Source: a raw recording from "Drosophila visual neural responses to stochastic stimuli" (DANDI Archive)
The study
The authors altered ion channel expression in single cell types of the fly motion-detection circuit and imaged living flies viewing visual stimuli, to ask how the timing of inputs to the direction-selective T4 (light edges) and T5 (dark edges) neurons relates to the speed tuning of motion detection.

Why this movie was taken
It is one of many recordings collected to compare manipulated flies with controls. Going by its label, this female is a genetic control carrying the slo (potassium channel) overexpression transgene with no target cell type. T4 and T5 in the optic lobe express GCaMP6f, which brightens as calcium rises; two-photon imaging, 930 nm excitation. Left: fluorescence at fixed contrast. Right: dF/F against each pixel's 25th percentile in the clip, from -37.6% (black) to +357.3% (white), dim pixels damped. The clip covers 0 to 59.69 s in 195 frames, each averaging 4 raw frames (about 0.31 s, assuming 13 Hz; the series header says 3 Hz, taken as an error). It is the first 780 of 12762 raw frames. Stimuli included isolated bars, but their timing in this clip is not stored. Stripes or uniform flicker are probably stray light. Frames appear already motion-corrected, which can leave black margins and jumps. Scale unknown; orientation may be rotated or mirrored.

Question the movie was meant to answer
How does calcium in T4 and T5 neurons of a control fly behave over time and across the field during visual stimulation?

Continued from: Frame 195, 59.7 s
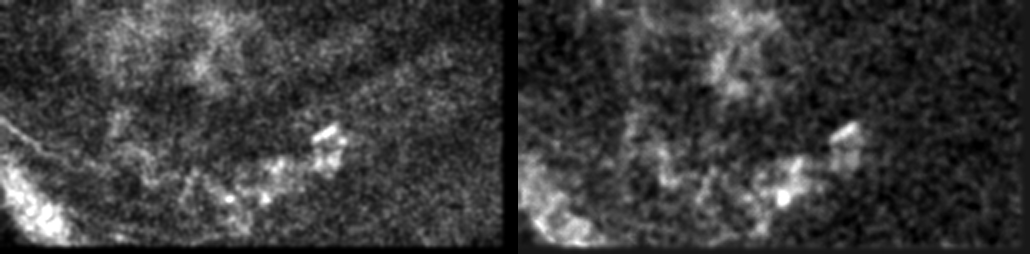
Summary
T4 and T5 neurons compare differently timed light or dark signals from neighbouring points in space. Preferred motion depolarises them, calcium enters and GCaMP6f brightens. Their retinotopic layout lets a moving edge excite neighbouring columns in turn.

The population alternated between rest and local bouts. Signals in the far neuropil and far corner at 1.2 s were nearly gone by 5.2 s. The first large bout began near 9.5 s; from 12.0 to 14.2 s activity passed along the band away from the dense corner, ending by 14.8 s, with a last brief response at the tissue edge at 15.4 s. A second bout, from 24.0 to 28.0 s, retraced part of that path. The third, from about 34 s, engaged groups on both sides of the dark gap, moved away from the corner at 35.1 s, turned back by 36.0 s and ended by 37.8 s. A fourth peaked at 48 to 49 s and retraced the third bout's return wave. A fifth began near 58.8 s and was still spreading at 59.7 s. Sites in the waves lost half their signal in about 0.3 to 0.6 s, close to the indicator's own decay, so calcium entry probably ended soon after drive did.

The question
Partly answered. In this control, T4/T5 calcium is low between bouts, then rises strongly in discrete clumps, often passing to neighbouring processes within 0.3 to 0.6 s. The clearest sequence runs from 12.0 to 14.2 s (a late stage is the 13.8 s frame); 34.5 to 36.6 s shows handovers in both directions, 37.8 s the near-complete recovery, 48.0 to 49.2 s another wave, and 59.7 s renewed spread.

Without stimulus timing, the movie cannot assign responses to bars, measure latency or speed tuning, or prove which responses are T4 and which T5. With 0.31 s frames, it cannot resolve the input timing that the study addresses, and one control cannot show an effect of slo.

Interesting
1. Activity repeats with a period of about 24.6 s: large bouts near 9.5, 34.2 and 58.8 s, smaller ones near 0, 24 and 48 s. Two other control flies with the same label show the same period in mean dF/F. A repeating stimulus is very likely (high confidence), though its paths vary. Aligning the full recording to the stimulus log would test this.

2. Within each cycle, a wave recurs along the same course and direction about 12.3 s later: 12.0 to 13.2 s then 24.3 to 25.2 s away from the corner, and 35.7 to 36.6 s then 48.0 to 48.9 s toward it. A uniform background, probably stray display light, rises around the first of each pair and falls around the second. A light edge followed by a dark edge would explain this, favouring T4 and then T5 (moderate confidence for the edges, low to moderate for the cell types). T4- or T5-specific drivers would test it.

3. The dense corner roughly doubled in brightness during the bouts with rising background but hardly changed in the others. It kept its resting pattern, including the ring seen at 36.6 s, and decayed more slowly than the waves, while neighbouring structures stayed sharp. Calcium in cell bodies is likelier than a focal shift (moderate confidence). A calcium-insensitive red marker and volumetric imaging would separate them.

